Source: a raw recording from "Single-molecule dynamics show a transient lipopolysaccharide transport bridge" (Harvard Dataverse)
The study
The authors film single dye-labelled subunits (LptA, B, C, D or E) of the machine that carries LPS from the inner to the outer membrane of bacteria, inferred to be live Escherichia coli, under several inductions and LPS-synthesis inhibition, each with controls.

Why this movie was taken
It is one of several recordings of labelled LptB, the cytoplasmic ATPase of the inner-membrane complex (subunit inferred from strain number), collected for tracking with and without an LpxC inhibitor. Here cells had half the MIC for 90 min (file name; compound unknown); nothing is added during filming. Single panel. Yellow to white: LptB by TIRF, which lights only the cell side next to the coverslip. Blue: cell bodies from one inverted phase-contrast still taken about 41 s earlier, repeated in every frame, so it cannot show change and may be offset. 150 frames, 0.10 s apart, 0 to 15.2 s, the start of a 51 s recording; spot-rich 30.7 µm crop, 0.080 µm per pixel. Smoothed, static background subtracted, fixed contrast; no bleach or drift correction. Spots may vanish by bleaching, blinking or leaving the lit zone; some may be dye on glass. Brightness and spot counts are not comparable between movies.

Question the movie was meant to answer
How do single LptB molecules move, or not move, in cells whose LPS synthesis is partly inhibited?

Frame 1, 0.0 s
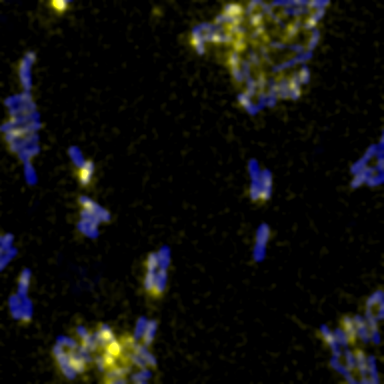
These E. coli cells build LPS at the inner membrane and export it through the Lpt machine. In work elsewhere, a dimer of the ATPase LptB sits on the cytoplasmic face of LptF and LptG, and its ATP hydrolysis pulls LPS out of the membrane. It then pushes LPS through LptC and a periplasmic LptA bridge to LptD/E in the outer membrane. A LptB dimer in a complete bridge should be nearly fixed, because outer-membrane proteins barely move and an inner-membrane protein linked to them slows to match [PMC5852019]. An unbridged inner-membrane complex should wander, and free cytoplasmic LptB would smear within a single 0.1 s frame. LpxC catalyses the first committed step of LPS synthesis, so partial inhibition asks whether scarcer substrate changes how often LptB is held.

The cells still lie as intact-looking short rods, singly and in packed microcolonies. Labelled LptB is uneven among them: discrete spots and haze fill parts of the colonies, while several isolated rods carry little. The brightest spots probably contain several molecules; the one at the field's edge overlaps a phase-dense body that may be a cut-off cell, so it need not be dye on glass. Signal spills past the outlines on the same side, by roughly 0.1 to 0.4 µm, so image offset could mimic polar placement. One frame cannot separate held from mobile LptB.

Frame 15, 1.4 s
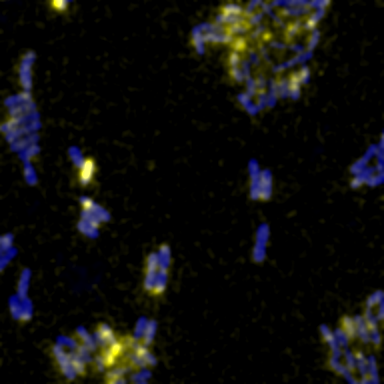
LptB seems to show two behaviours here: signal that rearranges within fractions of a second, and spots that stay put. In one isolated rod, LptB signal is concentrated toward one end, stretches and dims by 0.5 s, is compact and bright at 0.7 s, weakens again, then fills most of the rod at 1.4 s. Recovery rules out simple one-way bleaching. Because one fast molecule would dim as it smears, the bright, elongated signal probably comes from several molecules that move, blink or re-enter the lit zone. It need not be one LptB running the cell's length.

In the neighbouring rod cluster, a spot keeps its place near one cell end throughout, as expected for LptB held in a bridge, although 1.4 s is too short to exclude slow diffusion. A spot at the tip of the upper colony dims to a faint remnant by about 1.0 s, by bleaching, blinking or departure. The edge spot, which overlaps what may be a cut-off cell, stays fixed, arguing against appreciable drift. None of this yet isolates an effect of LpxC inhibition.

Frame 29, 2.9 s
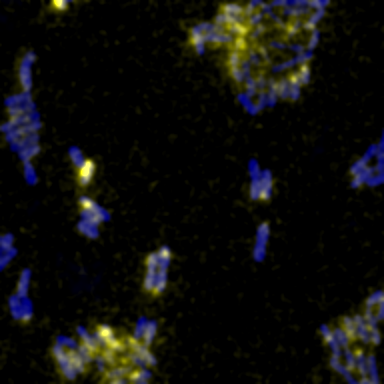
At least two pools of LptB remain held. The spot in the small rod cluster has now kept its place for 2.9 s, to within about 0.05 µm, and a second, dimmer spot at the end of a cell in a dim group of rods lying apart from the colonies has been just as still since the start. An inner-membrane complex diffusing at about 0.1 µm²/s, within the 0.05 to 0.40 µm²/s measured for a simple inner-membrane protein [PMC4276291], would typically have wandered about 1 µm by now. This supports anchoring, probably in bridges, although confinement at the pole or an aggregate would look similar.

In the isolated rod, LptB signal keeps redistributing: it splits into two spots at 1.6 s, is elongated again by 1.9 s and shifts along the cell afterwards without leaving it. This fits several mobile or blinking molecules. At the tip of the upper colony, LptB shows again from about 2.0 s close to where it had faded.

In the lower colony, a bright LptB spot dims slightly at 2.1 s, recovers in place, then is largely lost by 2.9 s, and another deep in the colony goes after about 2.2 s. Blinking, bleaching or departure fits each. The neighbouring spot that brightens was already present, so this is not evidence of a hop. Without the untreated control, none of this holding or movement can be assigned to LpxC inhibition.

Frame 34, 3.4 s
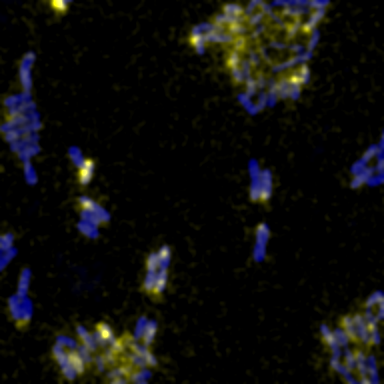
LptB continues to show both behaviours, with held spots the clearer of the two. In the small rod cluster, the spot near one cell end is still in place at 3.4 s, although fainter than at 3.0 s; fading without displacement fits partial bleaching or blinking of several dyes better than LptB release. A second candidate for held LptB lies in the paired rods, where a spot keeps its position at one cell end throughout. Its neighbour's signal flickers and rearranges, as mobile or blinking LptB would.

At the tip of the upper colony, the recovered LptB signal keeps strengthening, within about 0.2 µm of where a spot faded earlier. That fading therefore need not have been permanent bleaching: the molecule may have blinked, or another LptB arrived at or beside the same site. In the lower colony, a bright spot is dim at 3.0 to 3.2 s and recovers at 3.3 s almost in place, so intensity changes alone cannot be read as binding or unbinding.

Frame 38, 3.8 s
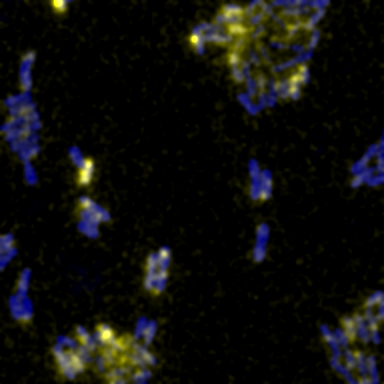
LptB now appears at new sites, which is more telling than the spots that simply stay. At the upper colony's lower edge, a spot rises within about 0.2 s, near 3.6 s, in the same rod as an older spot about 0.9 µm away, and stays put to 3.8 s. LptB captured from a fast pool would look like this, but so would a dye leaving a dark state.

In the paired rods, LptB lit about 0.6 µm in from one end at 3.4 s is joined by a second maximum about 0.6 µm farther along the cell at 3.5 to 3.7 s, and only that one remains at 3.8 s. Because both are lit together, neighbouring molecules switching on and off explain this at least as well as one LptB moving.

The LptB signal that reappeared at the upper colony's tip has sharpened into a compact spot and stays put. The test is still weak, since a complex diffusing at 0.1 µm²/s would typically move only about 0.4 µm in 0.4 s, less than a spot width. The small-cluster spot is a stronger case: it brightens at 3.6 s and fades by 3.8 s without moving, so its earlier dimming was not simply progressive bleaching.

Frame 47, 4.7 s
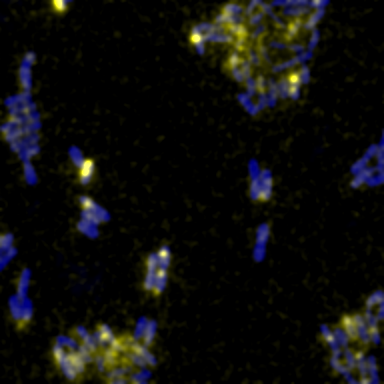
The best cases for held LptB now lie in the upper colony. At its lower edge, two spots about 0.9 µm apart in one rod both keep their places from 3.8 to 4.7 s, whereas an inner-membrane complex diffusing at 0.1 µm²/s would typically have moved about 0.6 µm. One of the pair brightens sharply at 4.5 to 4.7 s without moving. It was already present, so another LptB joining the site or a dye leaving a dark state fits better than a first capture. The small-cluster spot also remains, now for 4.7 s. Bridging probably holds these, though aggregates or polar confinement are not excluded.

The tip spot stays within about 0.2 µm and grows brighter and broader from 4.5 s, which suggests that a second molecule now contributes beside the first.

In the lower colony, LptB lights a second site about 0.8 µm nearer the colony edge at 4.1 to 4.6 s while the first stays lit, so what looks like stretching is two neighbours, both dimmer by 4.7 s. The isolated rod's LptB keeps redistributing, concentrating toward the neighbouring rod by 4.7 s.

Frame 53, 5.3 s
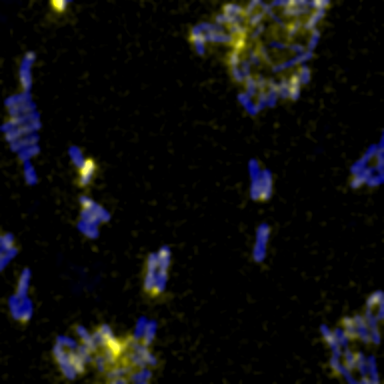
The bright LptB at the tip of the upper colony is lost, and not in one clean step. Its signal shifts about 0.4 µm into the cell between 4.7 and 5.1 s, then splits into two dim maxima about 0.6 µm apart by 5.3 s. Two molecules dimming one after the other explain this best, but a LptB briefly moving before it bleached or was released is also possible. The visible stay of about 3 s at the tip is only a minimum for how long any molecule was bound.

In the lower colony, a compact LptB spot emerges at 5.2 s, then brightens and elongates by 5.3 s. With no visible track leading to it, either capture from a fast pool or dyes switching on could account for it; the elongation suggests several molecules or some movement.

In the small rod cluster, LptB holds its place through its dimming at 5.3 s. So do the end spot in the paired rods, the pair of spots at the upper colony's lower edge and the spot in the dim rod group. The isolated rod's LptB keeps alternating between compact and elongated inside the cell.

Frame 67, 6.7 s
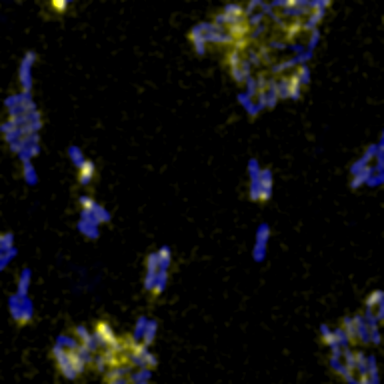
Lower-colony LptB seems to travel toward the colony edge, but established sites taking turns explain it better. The signal lies roughly 0.8 µm nearer the edge by 5.7 s and nearer still at 6.5–6.7 s, about 1.6 µm in total, along what looks like a rod's long axis. Yet each step passes through frames with both sites lit, at 5.5–5.6 s and at 6.5–6.7 s, and LptB had already shown at both of the nearer sites before 5 s. One unbridged complex diffusing at 0.1 µm²/s would typically cover only 0.5–0.7 µm in this time.

Held LptB is clearer: the small-cluster spot stays within roughly 0.1 µm to 6.7 s while its brightness fluctuates, which strongly disfavours free membrane diffusion. At the upper colony's lower edge, one of the two held spots fades at about 5.7 to 6.2 s and returns in the same place while the other stays lit. Spots at both ends of the paired rods also persist, whereas signal along one rod's side rises from about 5.8 s and is lost by 6.7 s, as transient LptB or blinking would do. At the upper colony's tip, a weak LptB spot remains. The isolated rod's LptB ends compact and dimmer.

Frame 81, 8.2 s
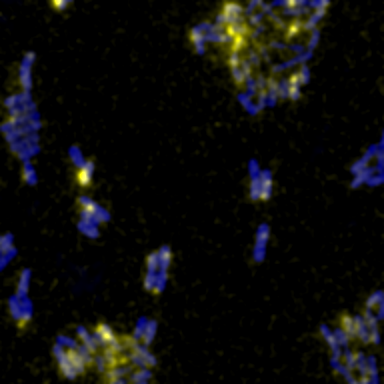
Recurrent LptB sites explain the lower colony better than a travelling molecule. A site roughly 0.9 µm inside the colony edge stays lit throughout, while LptB at the edge itself flares and fades: both are visible at 6.9 s, the edge is strongest near 7.2 s, weak at 7.5 s, strong again at 8.0 s and weaker by 8.2 s. Separate, flickering or exchanging molecules fit this easily.

The small-cluster LptB stays near its place until 7.7 s, then its centre shifts roughly 0.3 µm inward by 8.2 s. Other spots do not share this shift, so stage drift is unlikely. Either the complex has loosened or is moving within a confined patch, or a second LptB now contributes more light; permanent, rigid bridging is no longer assured.

The upper colony's two lower-edge spots and the spot in the dim rod group keep their places, and the weak LptB at the upper colony's tip brightens in place at 7.1–7.3 s. In the paired rods, LptB at one end persists while the opposite end brightens at 6.9 s and then fades. The isolated rod's LptB dims at 7.4 s, then concentrates about 0.5 µm nearer the small cluster by 8.0 s.

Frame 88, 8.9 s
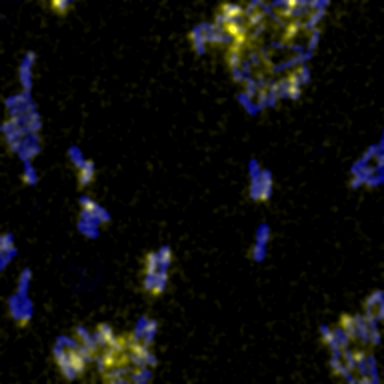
LptB in the isolated rod probably occurs as several independently behaving molecules. Its compact signal peaks at 8.3 s, stretches into two maxima along the cell by 8.6 s, then falls to weak, elongated haze by 8.7–8.9 s. The split favours dispersal or unequal switching-off among neighbours over one abrupt bleach, but bleaching, departure from the lit zone and release cannot be separated.

In the small cluster, LptB stays within about 0.2–0.3 µm of its shifted position, with no continuing inward run. The earlier shift was therefore probably confined movement or a change in which molecule dominated, rather than escape into free membrane diffusion.

In the lower colony, LptB at the edge fades after 8.6 s while the lasting site just inside it stays lit and another, roughly 2 µm deeper, brightens. LptB was also seen at that deep site in the first two seconds, so it is a recurrent site, and all three show together at 8.6 s, so this is not one molecule hopping. In the paired rods, the end spot persists while signal returns along one rod's side by 8.8 s, fitting repeated occupancy or blinking there.

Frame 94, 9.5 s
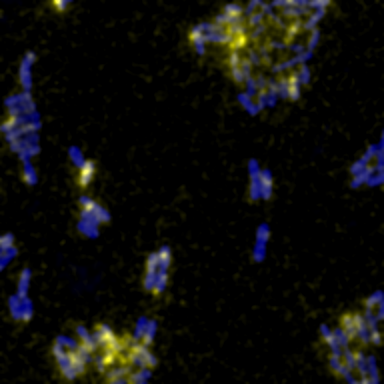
The movie's steadiest LptB is lost in a single step. In the dim rod group, the spot at one cell end had kept its place within about 0.05 µm since the start, with no wandering that grew over seconds, then falls to the level of the surrounding haze from one frame to the next at 9.1 s. A free complex at 0.1 µm²/s would typically have roamed well over 1 µm, the cell permitting. The spot was therefore tightly held for at least 9 s, probably in a bridge, and its single-step loss fits one dye bleaching, although sudden release into the cytoplasm would look the same.

LptB in the isolated rod recovers from haze, so its dimming at 8.7–8.9 s was not simply permanent bleaching. Signal gathers into a compact spot from 9.0 s, peaks at 9.2 s, then stretches along the cell by 9.4–9.5 s, as several molecules would.

At the tip of the upper colony, the weak LptB spot that has persisted since 5.3 s brightens in place at 9.3–9.5 s. In the small cluster, LptB fades at 9.1–9.2 s and recovers in place, supporting confinement. In the lower colony, the lasting site brightens at 9.0 s, then elongates and dims. The paired rods keep an LptB spot at each of two opposite ends.

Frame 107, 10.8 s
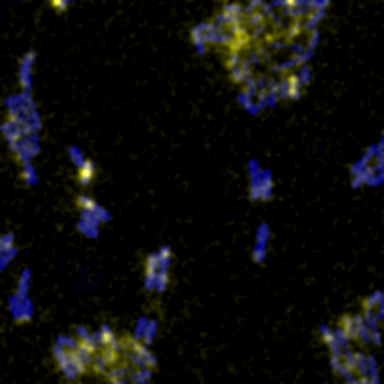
LptB in the isolated rod stays the most changeable pool. Its bright signal lies toward the small cluster at 9.9–10.1 s, is about 0.8 µm nearer the touching rod at 10.3 s, fades and breaks up by 10.6 s, then gathers into a compact spot mid-cell at 10.7–10.8 s. Several frames show two maxima, so molecules lighting in turn explain this better than one LptB shuttling, though some may move.

In the small cluster, LptB remains confined: its centre is back near its original place along the cell by 10.2 s, and by 10.8 s its signal also extends toward the cell end. The earlier inward shift therefore did not continue as escape; motion within a small patch or two neighbouring molecules explains it better.

The paired rods keep LptB at one end while the opposite-end signal fades after 10.4 s. At the upper colony's tip, the weak, long-lived LptB spot is finally lost by 10.0 s, whereas the two lower-edge spots stay about 0.9 µm apart and unmoved. The lower colony's lasting site near the edge repeatedly brightens in nearly the same place, while the deeper signal fades, again favouring fixed sites with blinking or exchange over travel.

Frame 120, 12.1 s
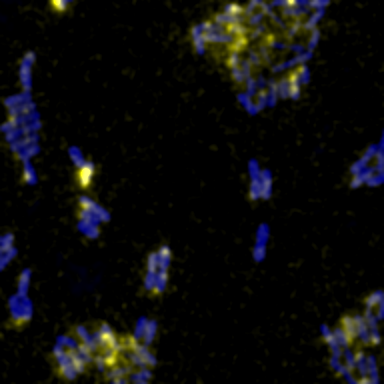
LptB remains held at several long-lived sites. At the lower colony's lasting site near its edge, signal repeatedly brightens and dims but stays within about 0.1 µm from 10.8 to 12.1 s, whereas a complex diffusing at 0.1 µm²/s would typically have covered about 0.7 µm. At the upper colony's lower edge, two spots about 0.9 µm apart likewise stay put, one dimming at 11.7–11.9 s and recovering close to its place. This fits bridged LptB, although an aggregate or several dyes at one spot remains possible. The lower colony's deep site, nearly 2 µm farther in, lights again from about 11.7 s, where LptB was seen twice before, again arguing for separate molecules at recurrent sites.

In the paired rods, LptB returns to one end by 11.0 s and keeps that place to 12.1 s, while the opposite-end spot also persists. Signal along one side is strong at 11.0 and 11.4 s, weaker at 11.9 s and nearly gone between, so blinking or brief visits to a recurrent site fit best.

LptB in the isolated rod is compact mid-cell at 11.0–11.1 s, weakens by 11.7–11.9 s, then brightens at two places about 0.9 µm apart by 12.1 s, again pointing to several molecules. In the small cluster, LptB fades without escaping.

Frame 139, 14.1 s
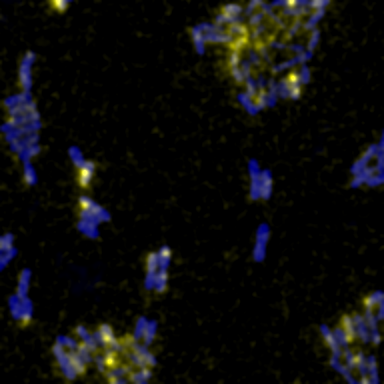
LptB persists at several recurrent sites, and most changes in signal are still exchanges of brightness rather than travel. In the small cluster, LptB weakens at 13.1 s and recovers by 14.1 s within about 0.2 µm, where a complex diffusing at 0.1 µm²/s would typically have covered about 0.9 µm over the interval. A second spot at another cell end at 13.5 s coexists with it, so it is not the same molecule hopping.

At the upper colony's lower edge, the long-held pair of LptB spots changes. The inner one stays fixed, while signal at the outer one moves about 0.4 µm farther from it by 12.8–13.3 s, widening their spacing from 0.9 to about 1.4 µm, and is dimmer and partly back by 13.8 s. Either this complex was loosened and moved within a small patch, or another LptB lit beside it as it faded. The inner spot brightens from 13.8 s. The lower colony's deeper site likewise outlasts its dimming edge site.

The isolated rod's LptB splits into two maxima about 1 µm apart at 13.8 s, then one dims, supporting several molecules. In the paired rods, one end spot that had lasted nearly the whole movie is lost at about 12.8 s while the opposite end persists; bleaching and release remain indistinguishable.

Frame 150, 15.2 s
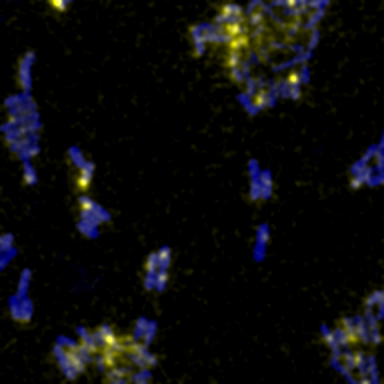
LptB remains held at several sites to the end of this excerpt. At the upper colony's lower edge, the inner spot stays within about 0.05 µm from 14.1 to 15.2 s, where a complex diffusing at 0.1 µm²/s would typically have moved about 0.7 µm. Its outer neighbour fades, so the two behave independently. About 3 µm away along the same edge, a new LptB spot strengthens and holds its place to 15.2 s, with no visible track leading to it, as capture or a dye switching on would look. The small-cluster LptB also stays in place, as does one end spot in the paired rods, where a recurrent site midway along the cell brightens by 14.8 s.

The isolated rod's LptB signal shifts about 1 µm toward the small cluster, but both sites were already lit before 14.8 s and both show at 15.0 s. Unequal blinking or exchange between nearby sites therefore explains this better than one travelling molecule. The lower colony's sites likewise keep changing in brightness.

Overall, confinement is better supported than free membrane diffusion for the visible LptB, probably through bridges, although aggregates remain possible. Fast cytoplasmic LptB would escape detection, and any LpxC effect needs the untreated control.

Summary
In work elsewhere, LptB dimers on the cytoplasmic face of LptF/LptG hydrolyse ATP to pull LPS from the inner membrane and push it through LptC and a LptA bridge to the outer membrane. LptB in a complete bridge should be nearly fixed.

In these partly inhibited cells, some LptB stayed put. In a dim rod group, one spot kept its place within about 0.05 µm from 0 to 9.1 s, then vanished in a single step. In the small rod cluster, LptB kept its place to 7.7 s, shifted about 0.3 µm by 8.2 s, was back by 10.2 s and stayed confined to 15.2 s. At the upper colony's lower edge, two spots stayed about 0.9 µm apart from 3.6 to about 12 s; the outer then shifted about 0.4 µm and faded, while the inner lasted to 15.2 s. At that colony's tip, bright LptB lasted to about 5.0 s, and a weak spot remained until about 9.8 s.

Other LptB signal rearranged. The isolated rod's signal repeatedly split, dimmed and recovered, and lower-colony sites lit in turn, most simply through several molecules blinking, exchanging or moving locally. Colony haze persisted and could hide mobile LptB.

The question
Partly answered. Confinement is the better-supported behaviour for visible LptB: the steadiest spots moved a few hundredths of a micrometre over seconds, far less than at an assumed 0.1 µm²/s, within the 0.05 to 0.40 µm²/s tracked for a simple inner-membrane protein [PMC4276291]. Bridges probably hold them, since inner-membrane proteins linked to the outer membrane slow this way [PMC5852019], but aggregates, polar confinement or successive molecules at one site remain possible.

Free movement is not shown convincingly. The best candidates, in the paired rods at 3.4–3.8 s and the lower colony at 5.3–6.7 s, each show old and new positions lit together, so neighbouring sites taking turns explain them at least as well. Crowded spots, blinking and blurring of fast LptB prevent a mobile fraction or bound lifetime from being read. Untreated cells of this dataset also hold LptB spots, one fixed for 15 s, so holding is not itself an effect of inhibition. In other work, LpxC inhibitor at the full MIC led to loss of LptA and LptD [PMC8727689], which predicts fewer bridges; this movie cannot show whether that happened here.

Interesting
1. LptB sites recur. The lower colony's deep site was lit at 0–2.2 s, again at about 8.6–9.8 s and from 11.7 s; its edge site also flared repeatedly. A lasting bridge might exchange LptB, or one dye might go dark. The recurrence is fairly clear, its cause uncertain. Two-colour LptB with labelled LptD, plus fixed-cell blinking controls, would separate these.

2. LptB in the isolated rod redistributes but is not seen crossing into the touching rod, which stays dim throughout. If these are sisters, division may have sealed both cytoplasm and inner membrane. Confidence is low, since uneven labelling or contact with the coverslip could mimic this. A membrane stain and bleaching of a freely diffusing cytoplasmic protein would test it.

3. Several persistent spots lie near cell ends, perhaps reflecting stable polar bridges. Confidence is low, because spots are few and the outlines are offset by roughly 0.1 to 0.4 µm. Simultaneous outlines, polar aggregation markers and an LptB mutant unable to bind LptF/LptG would test this.

